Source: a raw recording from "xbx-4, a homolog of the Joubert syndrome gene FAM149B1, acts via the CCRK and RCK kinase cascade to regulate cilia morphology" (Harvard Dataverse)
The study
The authors examine XBX-4, the C. elegans homolog of the Joubert syndrome protein FAM149B1, in sensory cilia of live wild-type worms and of dyf-18 mutants (DYF-18 is the worm's CCRK kinase). The movies were collected to make kymographs and to measure particle velocities where possible; recordings filed as not moving or discarded were deposited too.

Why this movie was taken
It is one of the wild-type recordings of the AWA olfactory neuron, whose cilia are in the head. Grey is XBX-4::GFP, expressed from a gpa-4-derived AWA promoter (promoter and tag order inferred from the file name). Dendrites and tissue autofluorescence may also be visible. Single plane, one channel, 512 x 512 px, 0.133 µm per pixel; 367 frames, 0.262 s apart, 0 to 96.1 s, each the mean of three raw frames, so very fast changes are blurred. Contrast is fixed, with gamma 0.51; bright spots may clip, and bleaching is not corrected. The stack was probably motion-aligned: shifting black edges and whole-image jumps or rotations can be artefacts. No stimulus is recorded; age, immobilisation and orientation are unknown.

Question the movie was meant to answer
Where is the XBX-4::GFP signal in the wild-type AWA neuron, and does any of it move within the cilia; if so, in which direction and how fast?

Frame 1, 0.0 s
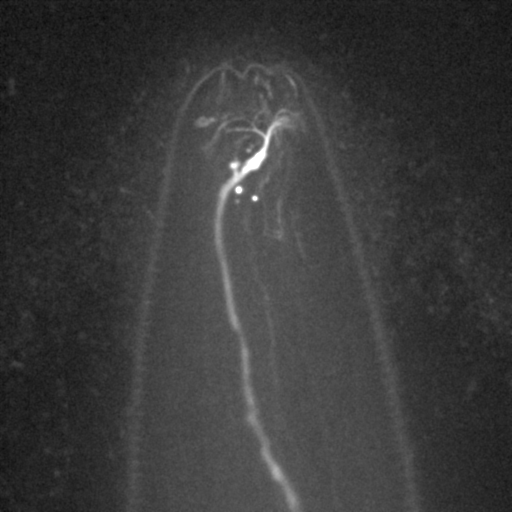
AWA is one of the paired amphid olfactory neurons of the worm's head. Its dendrite runs forward to the nose and ends in a cilium that, in other work, branches into a tree-like array within the amphid sheath glia and carries odorant receptors such as ODR-10, the diacetyl receptor. Cilia make no protein of their own, so cargo travels up the dendrite, passes the periciliary membrane and transition zone, and is carried along microtubules by intraflagellar transport, with kinesin-2 motors moving outward and dynein returning. The recording asks whether XBX-4 travels that way or simply resides in the cilium.

At the start, XBX-4::GFP fills the dendrite and enters the cilium. It is brightest in the swollen dendritic ending, probably the periciliary compartment, although clipping and the greater thickness of the ending prevent a concentration estimate. From it a bright ciliary stalk gives off fine, fainter curved branches and ends in a diffuse tuft, so the arbor appears well formed. A round body joins the distal dendrite by a short neck, and detached bright bodies lie nearby. These may be shed vesicles, perhaps taken up by glia, since sensory neurons can shed excess ciliary protein this way [PMC8492061]. One frame cannot show transport.

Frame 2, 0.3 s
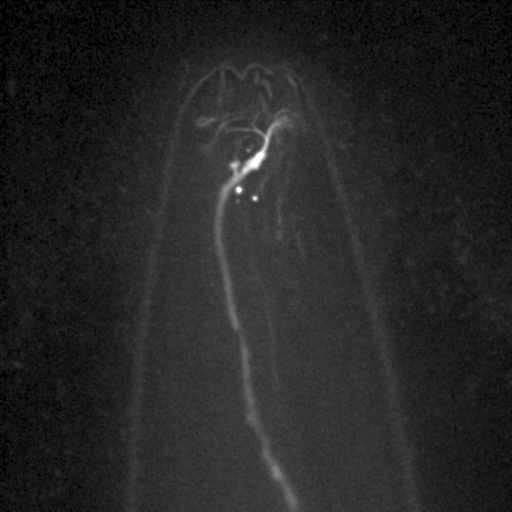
XBX-4 has not visibly redistributed in this quarter-second: the dendrite, its swollen ending, the ciliary stalk and the branches keep their form and position. Everything is dimmer, including tissue autofluorescence and the background outside the worm, so this is a drop in illumination or detection, probably with some bleaching, rather than XBX-4 leaving the cilium. Intraflagellar transport in other worm cilia runs at about 0.5 to 1.3 µm/s, only one to three pixels in this interval, so the stillness does not yet argue against transport.

With less clipping, XBX-4 is seen to be strongest in the distal part of the swelling, next to the ciliary stalk, and to taper back into the dendrite. This fits a pool at the ciliary base, though thickness may still contribute. The body on the short neck, called round earlier, is in fact lobed and still attached, as a budding or persistent dendritic outgrowth could be; no release is seen.

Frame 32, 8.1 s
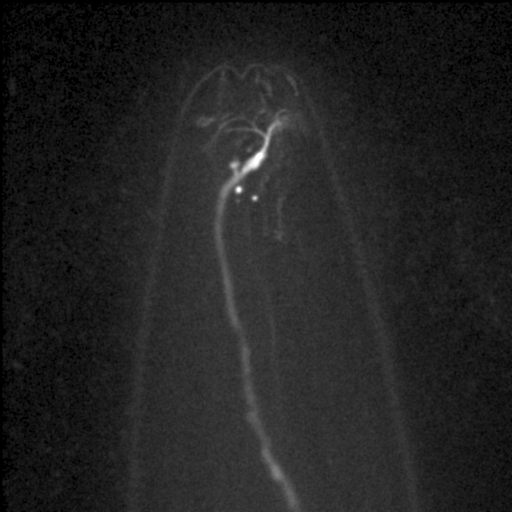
AWA keeps most of its XBX-4 in the swollen dendritic ending, with less along the ciliary stalk and little in the branches, but part of the stalk signal is moving. Faint pulses leave the distal edge of the swelling and run outward along the stalk, which is some 5 to 6 µm long, at roughly 1 µm/s; two are suggested, near 3 s and 5 s. Their speed lies within the worm IFT range cited earlier, so XBX-4 is probably carried by or with kinesin-2-driven trains, though no train marker is present. No matching inward pulses stand out. Because each pulse adds little to a large steady pool, the overall distribution hardly changes.

The branches change modestly. The outer arc shows more continuously, the small loop near the fork is clearer, and the distal tuft looks more diffuse. The nose tissue and head outline shift too, so a small tilt or focus change is more likely than branch growth. The lobed outgrowth stays attached and the detached bodies hold their places, so neither release nor transport of them is seen. Slight further dimming probably reflects bleaching.

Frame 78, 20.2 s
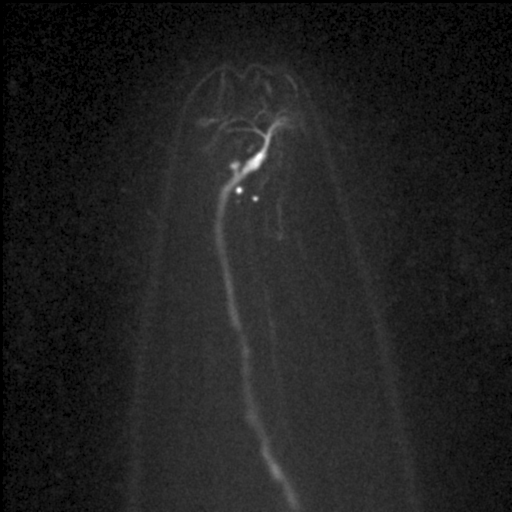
AWA sends XBX-4 outward along the ciliary stalk while its large pool at the ciliary base stays in place. One clear pulse leaves the swelling at about 8 s and travels nearly 4 µm toward the tip by about 12 s, at close to 0.8 µm/s; another follows at about 18 to 21 s, at about 0.7 µm/s. This steady, directed movement fits anterograde intraflagellar transport better than diffusion, which would spread both ways. Each pulse is only about a tenth brighter than the stalk around it, so the base neither drains visibly nor does the arbor fill. No return pulse is resolved, although faint or sparse ones could be missed.

The small loop near the fork now resolves as a fine branch arching toward the nose, while the tip of the stalk blurs into a softer tuft. Nose structures sharpen and fade at the same time, and a branch is unlikely to extend microns in seconds, so a slight tilt or focus shift probably reveals existing membrane. The faint spot beside the swelling now looks elongated or double, perhaps for the same reason. The necked outgrowth remains attached, which favours a stable protrusion, or slow budding, over rapid shedding.

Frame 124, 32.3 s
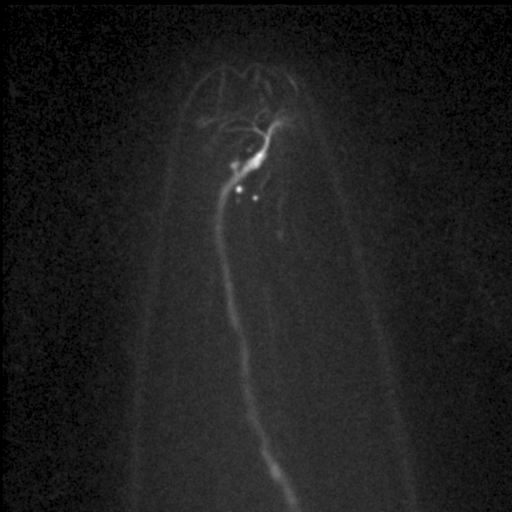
AWA continues to load XBX-4 into the cilium and move it outward. A pulse leaves the swelling at about 22 s, starts slowly, then runs along the stalk at about 0.8 µm/s and seems to continue into the side branch by about 28 s. An acceleration near the base would fit kinesin-2, which in other amphid cilia speeds up after crossing the transition zone [PMC11043347]. The pool in the swelling still outshines the stalk, so this traffic is a small moving fraction on top of a large steady one; no return pulse is resolved.

The arbor changes appearance reversibly. The fine loop near the fork is bright at 22 to 24 s, fades at 26 s and is weakest at about 30 s. The outer arc varies less, dimming briefly at about 22 s and recovering by 26 s. Such reversals within seconds argue against branch growth. Small head movements probably bring different membranes into focus, although XBX-4 passing into the branches may add to the changes.

Two detached bodies shift together by only about 0.1 µm toward the nose, more like slight tissue movement than directed transport. The necked outgrowth stays attached.

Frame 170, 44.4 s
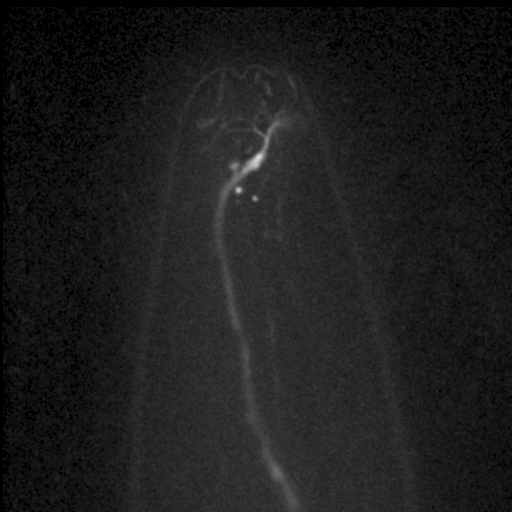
AWA goes on moving XBX-4 outward through the stalk, while most of it stays at the ciliary base. One pulse passes the fork into the side branch at about 33 to 37 s, and another crosses much of the stalk at about 38 to 43 s, both at roughly 0.6 to 1 µm/s. Delivery is therefore shared between the main stalk and its branches. No return pulse is resolved. The dendrite behaves differently: its small varicosity, far behind the nose, stays put. Dendritic cargo moving at around 1 µm/s, as seen in other worm neurons, would have travelled some 12 µm, so this is more likely a local thickening or stationary pool than a package of XBX-4 on its way to the cilium. Smooth or sparse traffic past it could still be missed.

The outer arc is clear again at 44 s and can be followed as it curves back from the nose, while the fine loop fades after being bright at 38 s. This fits membranes passing in and out of focus rather than remodelling. The two detached bodies settle about 0.1 µm back from the nose, reversing their earlier shift, and dim along with the neuron, so bleaching or focus is likelier than loss of XBX-4. The necked outgrowth remains unreleased.

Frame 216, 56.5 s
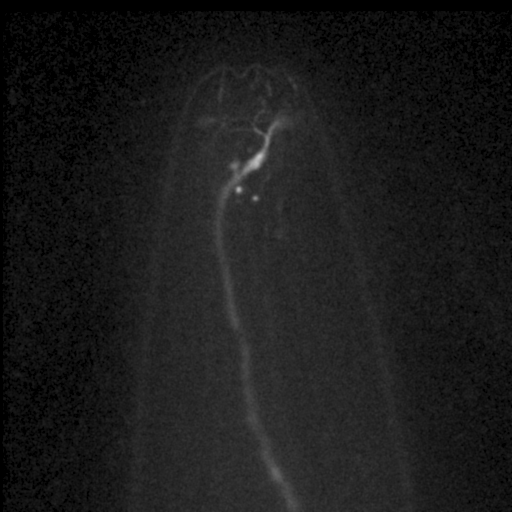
AWA still holds most of its visible XBX-4 at the ciliary base, and the outward traffic continues but is fainter. Weak pulses cross the stalk between about 48 and 53 s and again from about 55 s, at roughly 0.6 to 1 µm/s, and the first seems to reach the side branch. No return pulse is resolved. The dendritic varicosity also remains in place, now for at least 24 seconds, strengthening the case for a local thickening or stationary pool rather than moving cargo.

The swelling, varicosity and detached bodies all dim modestly, which fits bleaching with some defocus better than export from the base. Bleaching also makes each pulse harder to see, so weaker pulses need not mean less transport. Since the whole visible neuron is illuminated, bleached molecules may simply be exchanging with other bleached ones; locally photobleaching the cilium would test turnover directly.

The outer arc dims at about 50 s and then recovers against the general fading, while the fine loop is brighter from about 52 to 56 s. This again favours small head movements over remodelling. The detached bodies move less than 0.1 µm noseward, and the outgrowth stays attached.

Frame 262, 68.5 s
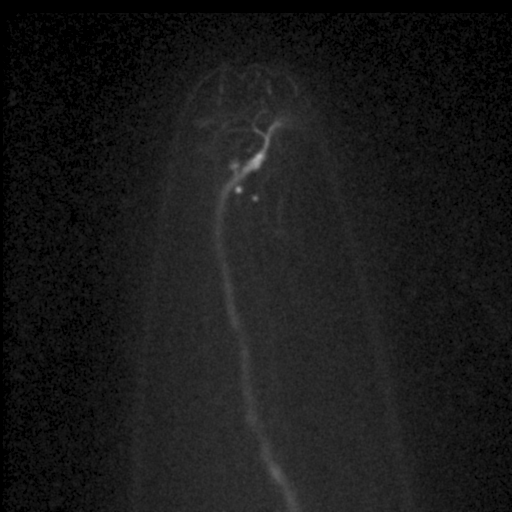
AWA sends its clearest pulse of XBX-4 so far out of the ciliary base: it enters the stalk at about 62 s and runs some 3 µm outward by about 66.5 s, at about 0.65 µm/s, and can also be followed into the root of the side branch. Weaker pulses precede it at about 59 to 61 s, and another enters the stalk at about 66 s. Outward movement far exceeds anything moving inward, so XBX-4 in the stalk is not simply resident. Even so, the base remains brightest and does not visibly empty, so it is probably refilled or much larger than the exported fraction. The dendritic varicosity has now held its place for about 36 seconds, so it is unlikely to be cargo in steady transit, though a paused carrier remains possible.

The fine loop near the fork fades until about 62 s and is back by 65 s, before the pulse could have travelled that far, while the outer arc weakens. Small tilts of an arbor spread through depth could produce such changes, so focus still explains this better than delivery or remodelling.

Both detached bodies stay in place and dim, the one farther from the dendrite more clearly, probably through bleaching and defocus. The necked outgrowth remains attached, again with no sign of shedding.

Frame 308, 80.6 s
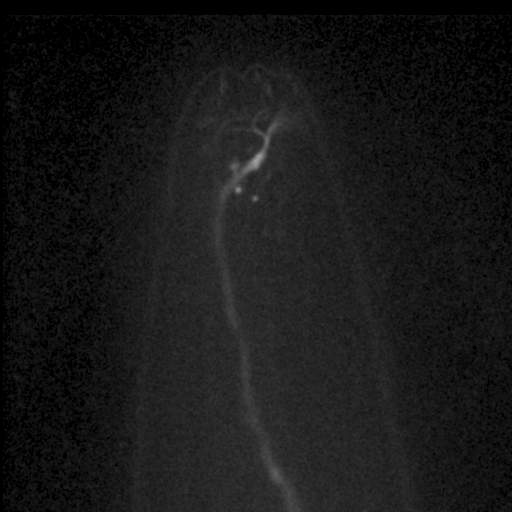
AWA still keeps XBX-4 concentrated at the ciliary base, and outward traffic in the stalk is harder to see. The pulse that entered at about 66 s seems to pass from the fork into the fine loop between about 68 and 71 s, at very roughly 1 µm/s, which suggests that XBX-4 can be carried into a thin branch as well as along the stalk. A weak outward pulse follows in the stalk at about 72 to 75 s. Bleaching has cut the signal, so fewer visible pulses need not mean less transport, and no return pulse is resolved. The dendritic varicosity has now stayed within a few tenths of a micron for about 48 seconds, making a local thickening or anchored pool likelier still than a paused carrier.

The arbor looks different mainly at the end of the interval: the branch arching away from the fork becomes easier to follow, while the fine loop is a little fainter and the stalk's tip softens into its tuft. The nose outline softens as part of the body edge sharpens, so the head has probably tilted slightly through the focal plane. The softened tip is therefore poor evidence that the cilium shortened or lost XBX-4.

The detached bodies stay in place. The outgrowth remains beside the dendrite, but its neck is fainter, probably from defocus; no separation is seen.

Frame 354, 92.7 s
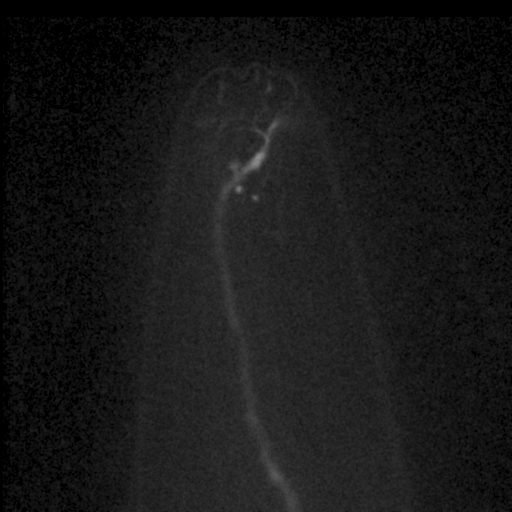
AWA ends the interval with another clear outward pulse of XBX-4: it leaves the ciliary base at about 88.5 s and reaches the stalk's tip at about 92.5 s, moving at about 1 µm/s. The overall arrangement is as before, with XBX-4 strongest in the swelling, weaker in the stalk and faint in the branches, so the moving fraction remains small beside the steady pool. No return pulse is resolved. The dendritic varicosity has now held its place for about 60 seconds, in keeping with a local thickening or anchored pool.

The stalk's tip, which had blurred into its tuft, is a distinct rod again as the pulse arrives, so delivered XBX-4 may contribute to its recovery. The outgrowth's neck reappears too, and the nose outline sharpens as the body edge fades, so the head has probably also tilted back. Either way the cilium had not shortened and the outgrowth had not detached. Meanwhile the fine loop, clear at about 91 s, nearly disappears and the swelling looks softer, as expected if some membranes come into focus while others are lost.

The detached bodies shift only about 0.1 µm noseward, within the earlier jitter. A large steady pool with outward, motor-like traffic through the stalk fits best; how XBX-4 returns remains open.

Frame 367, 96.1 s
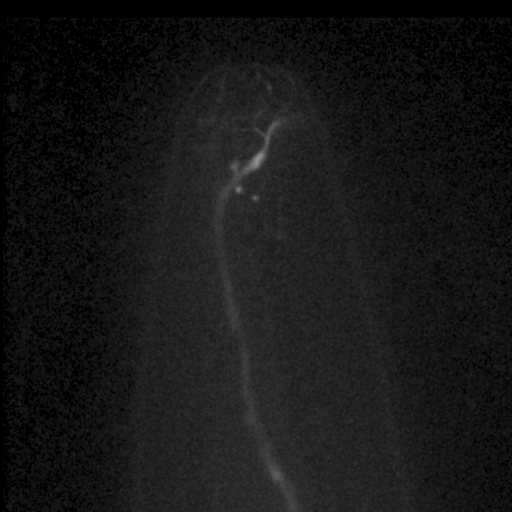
AWA ends the recording with XBX-4 still concentrated at the ciliary base, weaker in the stalk and faint in the branches. These last three seconds are too short and dim to time a new pulse. The varicosity and detached bodies hold their places, and the outgrowth stays attached.

The fine loop, nearly lost at 92.7 s, returns within about three seconds as a branch some 3 µm long arching toward the nose, while the outer arc changes little. Building that much cilium so quickly is implausible, so existing membrane has probably come back into focus, perhaps helped by XBX-4 arriving along it. Both arc and loop seem to continue from the same side branch, suggesting that it divides at different depths, though overlap could mimic this. The stalk's tip now bends into its tuft, probably because the focus has shifted.

Over 96 s, the visible evidence favours a large XBX-4 pool at the base with a smaller fraction moving outward along the stalk and into the side branch at about 0.75 µm/s. Return traffic is not resolved and may be too faint or sparse to see.

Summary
AWA builds its ciliary proteins in the cell body and sends them up the dendrite to a branched cilium at the nose. In other worm cilia, kinesin-2 and dynein then carry cargo along the microtubules. Here XBX-4::GFP fills the dendrite, is brightest in the swollen ending that is probably the periciliary compartment, and continues more weakly into the stalk and fine branches.

From 0 to 96.1 s that arrangement holds while the whole signal dims: abruptly by 0.3 s, from an illumination or detection change, then gradually, mainly from bleaching. On top of this steady pool, faint pulses of XBX-4 leave the base and run outward along the stalk, clearest at about 8 to 12, 18 to 21, 62 to 66 and 88 to 92 s, and some continue into the side branch. Each is only about a tenth brighter than its surroundings, so the base does not visibly empty. The loop, arc and tuft also fade and return within seconds, too fast for remodelling and probably mostly small head tilts. A dendritic varicosity, two detached bodies and a necked outgrowth stay in place.

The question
The movie answers most of the question. XBX-4::GFP occupies the dendrite, its swollen ending, the ciliary stalk and the branches. Higher brightness at the base may partly reflect thickness, and without a transition-zone marker the exact ciliary boundary is inferred.

XBX-4 does move within the cilium. Along the stalk the movement is outward, at about 0.75 µm/s overall and 0.65 to 1 µm/s for the clearest pulses, perhaps faster farther from the base. Nearby tissue and the dendrite show no such directed signal, so head motion is an unlikely cause. The speed fits anterograde intraflagellar transport, which in AWA has been followed in the stalk and only very rarely in thin branches [PMC11593760], but no train marker is present here. No return movement is resolved: frequent return pulses as bright as the outward ones should have shown, whereas dim or sparse ones would not. No directed traffic is seen in the dendrite.

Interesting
First, XBX-4::GFP fills a necked outgrowth on the distal dendrite, with round bodies nearby. They could be stages of shedding toward glia [PMC8492061], or the outgrowth could be a small branch of the periciliary compartment, which forms in AWA when transport is blocked for long [PMC11593760]. No release occurs, and the bodies might belong to another process. Confidence is low; a membrane marker, a glial marker and longer z-stacks would test it.

Second, from 32 s onward the detached bodies, outgrowth, stalk and base all fade to about 30% of their signal, while the dendrite farther back keeps nearly half. The bodies therefore give no sign of being specially sealed. Unbleached XBX-4 entering from the unseen cell body may refill the rear dendrite first. Confidence is low, because focus and background differ along the neuron; local bleaching and recovery would test it.

Third, a dyf-18 recording from the same deposit also shows outward XBX-4 pulses, at about 0.4 µm/s near the ciliary base and 0.7 µm/s farther out. XBX-4 may therefore still be transported outward without CCRK, but enter more slowly. Confidence in the outward movement is high and in the slowing low, since this compares single neurons; many cilia with a transport marker are needed.

